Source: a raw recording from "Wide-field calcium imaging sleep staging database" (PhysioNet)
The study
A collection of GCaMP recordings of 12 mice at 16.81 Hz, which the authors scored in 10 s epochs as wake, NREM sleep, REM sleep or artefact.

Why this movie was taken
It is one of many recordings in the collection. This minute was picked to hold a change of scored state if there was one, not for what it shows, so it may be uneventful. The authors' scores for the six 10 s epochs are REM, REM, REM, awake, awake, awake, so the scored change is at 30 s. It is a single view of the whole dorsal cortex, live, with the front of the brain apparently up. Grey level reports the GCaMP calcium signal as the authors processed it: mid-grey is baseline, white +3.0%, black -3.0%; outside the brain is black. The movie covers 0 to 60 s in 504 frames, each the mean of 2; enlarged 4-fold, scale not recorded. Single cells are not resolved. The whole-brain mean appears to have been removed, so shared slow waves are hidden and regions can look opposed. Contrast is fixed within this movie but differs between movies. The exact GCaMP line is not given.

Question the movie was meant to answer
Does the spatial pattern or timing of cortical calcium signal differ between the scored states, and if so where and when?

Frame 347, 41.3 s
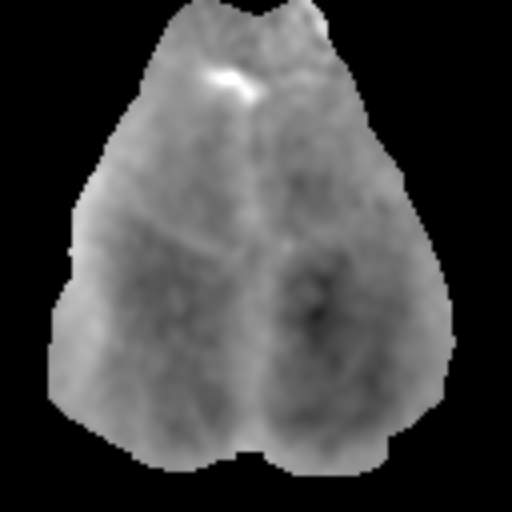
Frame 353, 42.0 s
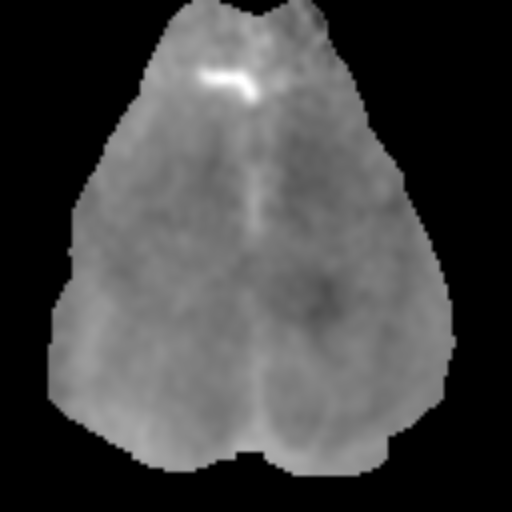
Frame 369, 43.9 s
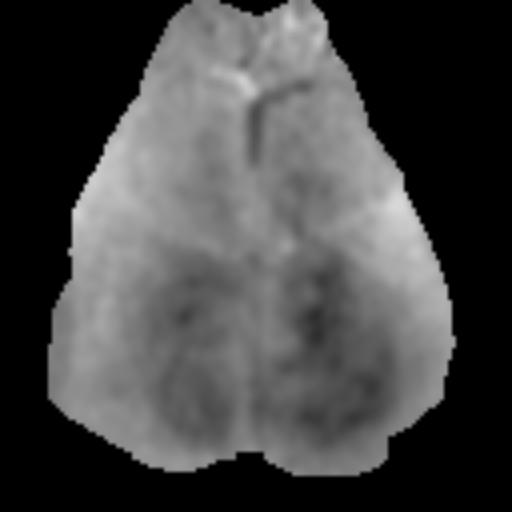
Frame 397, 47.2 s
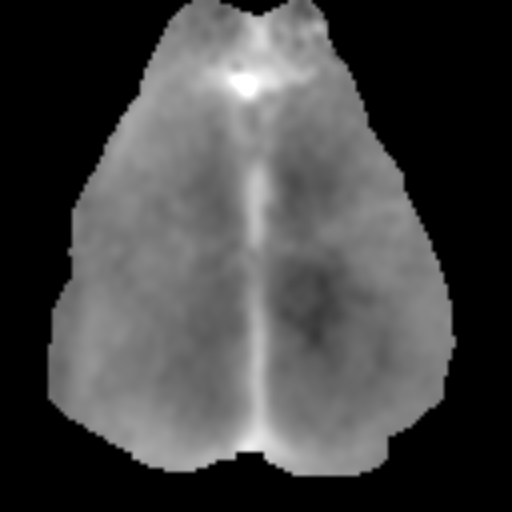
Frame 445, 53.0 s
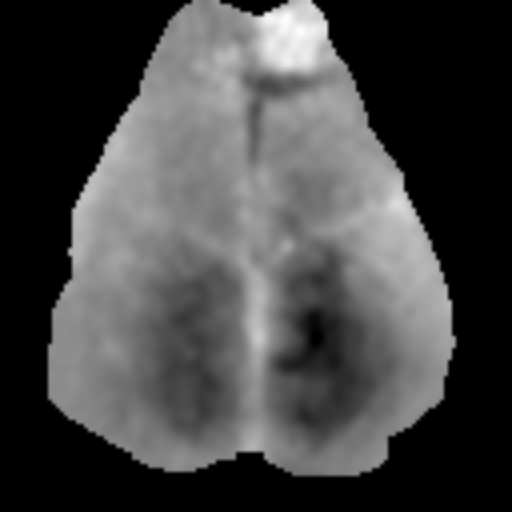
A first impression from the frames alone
Sharp edges and lateral brightening switch hemisphere after the near-complete reset at 42 s. Seen: up to about 41 s the strongest oblique line and brightest lateral margin lie opposite the low parietal patch. After the field flattens at 42.0-42.7 s, the patch-side oblique line becomes the strong one (43.9, 44.4, 53.0, 59.9 s), while the opposite posterior margin is even low at 47.8-49.5 s. Inference: the brain may have settled in a different position about 12 s after scored waking. That could also account for the patch changing form, so the late-wake difference might be mechanical. A real change in which somatosensory side is more active remains possible.

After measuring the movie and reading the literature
Lines switch side after waking; cause unresolved
In one recording of one mouse, the sharper of two oblique marks moved from the left to the right side of the brain image about 12 seconds after scored waking, mainly because the left side faded; no clear sideways movement was measured, but the cause cannot be settled from these processed frames.

The decisive test, registering raw fluorescence, could not be run: only processed ratio frames exist here. What follows is one movie of one mouse.

The mouse is scored awake from 30 s. Through REM and the first 12 s of wake the cortex repeats one event: both parietal regions go low while the lateral margins, chiefly the left, go high. Fine texture is nearly identical across the scored change (r 0.97-0.98), so the pattern does not change at 30 s.

The first reader reported that sharp lines and bright margins switch side after 42 s. For the lines this holds: the right exceeds the left in 3% of frames before 30 s, 10% from 30 to 41.5 s and all frames after 43.5 s. An earlier measurement of mine, off the left line's peak, had wrongly weakened this. For the margins it is a loss on the left. At matched patch depth the left drops 0.7-1.1% and the right does not rise. The old pattern returns at 44-45 and 54 s while a second is added over 8-16 s, so a single switch at 42 s is too simple.

Did the brain settle elsewhere? Texture at 43.5-46.5 s lies within 0.5 pixel of its place at 6-9.5 s, with an injected shift recovered. Shift terms explain at most 1% more of any period, while injected shifts explain 8-23% more. But the fits reach about 0.5 pixel late, registration there is poor, and the test follows ratio texture rather than raw anatomy. Tilt, focus change or sliding under fixed skull marks is untested. A late plateau with one template would suit a settled position.

My leading account, a slow vascular or optical residue, is inferred (about 42%). REM vessel dilation reversing on waking is published, but within seconds, and not in venules. The line switch repeats in 0 of 3 other recordings of this mouse. The texture change is not special to waking from REM: contrast is 0.43, 0.49 and 1.08 in three REM-to-wake movies but 0.44, 0.31 and 0.33 in three without REM. Symmetry of the late lines proves little, since 14% of random lines are as symmetric. Averaging two frames would not make a slow change, but mean removal can make one side's change look like opposition, and a different baseline could shift which side looks bright. A true one-sided sensory change remains possible.

The record does not report this; the source paper was not found. The value is mainly a caution against reading late-wake maps in this minute as calcium activity alone.

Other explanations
1. Out-of-plane tilt, focus or pressure change (first reader's mechanical idea, broader form), about 22%. For: broad asymmetry, strongest at the edge; late pattern may plateau from 50 s, as a settled position would. Untested: needs raw frames.
2. In-plane brain or camera shift, about 10%. Against: 43.5-46.5 s registers on 6-9.5 s at 0-0.5 px in four regions, r 0.82-0.93, and an injected shift is recovered. Without the late template as a regressor, gradient terms add at most 0.01 to R2 at every period, against 0.08-0.23 for injected shifts. For: the same fit gives up to 0.5/-0.56 px at 47-51 s and -0.53 px at 56-60 s; registration gives up to 1.5/-3 px there at low correlation (0.30-0.86). The earlier limit of 0.27 px included the late pattern as a regressor, which could absorb a shift, so it is withdrawn. The test follows the old ratio texture, not raw anatomy; skull marks could stay fixed over a sliding brain.
3. Real lateralised somatosensory change, about 14%. For: bilateral lateral bursts with a right-sided spot at 44 and 53 s. Against: right margin does not rise for matched depth; slow persistent component.
4. Processing (mean removal, authors' baseline or haemodynamic correction), about 12%. Mean removal can lift or lower one side when the other changes; it alone cannot create a new fine texture, but imperfect correction could.

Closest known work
Nearest opened: PMC7758068 (Turner 2020), passages read: arterioles dilate in REM and constrict to baseline within a few seconds of waking. Same: REM-to-wake slow optical change. Differs: haemodynamic and two-photon signals; no hemispheric line switch in passages read; faster.
PMC9941497 (2023), passages read: pial artery dilation in REM, constriction upon awakening; no such change in venules, which weakens a venous reading of the pale lines here.
PMC12119086 (2025), passages read: spatially uneven haemodynamic occlusion in GFP mice; brain movement treated as a separate, comparably small effect. Not sleep.
PMC9653484 (Wang 2022), passages read: widefield GCaMP in sleep, global signal removed, main components generally symmetric; its authors judged movement negligible.
Left as new: only a descriptive single-movie side change of lines, cause unknown.

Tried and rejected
- Off-centre left line replaced by a peak-centred one; this restored the first reader's line switch.
- Claim that 3 of 3 REM-to-wake movies change texture specially: rejected, the NREM-to-wake movie fc10 scores 0.44, equal to this movie.
- Line symmetry as proof against shift: demoted after the random-line null.
- Gradient fit including the late template: replaced.
- Right posterior margin in a check: ROI caught the rim of a mask hole; not used, nor its regression in a check.
- Fine/coarse power as motion test: 0.39 before, 0.33 after, did not separate movies.
- Midline tracking: 60-66 px when weak or dark, unreliable; bright spot stays at row 61, column 71-72.
- Clipping minor: 0.24% white, 0.05% black.
- Frame jumps: largest at 8.2 and 53.2 s, but 41.2 and 41.9 s are in the top twelve, which leaves a small abrupt event near the flattening possible.
- Old or late pattern in other Ms7 movies: weak, mixed correlations.

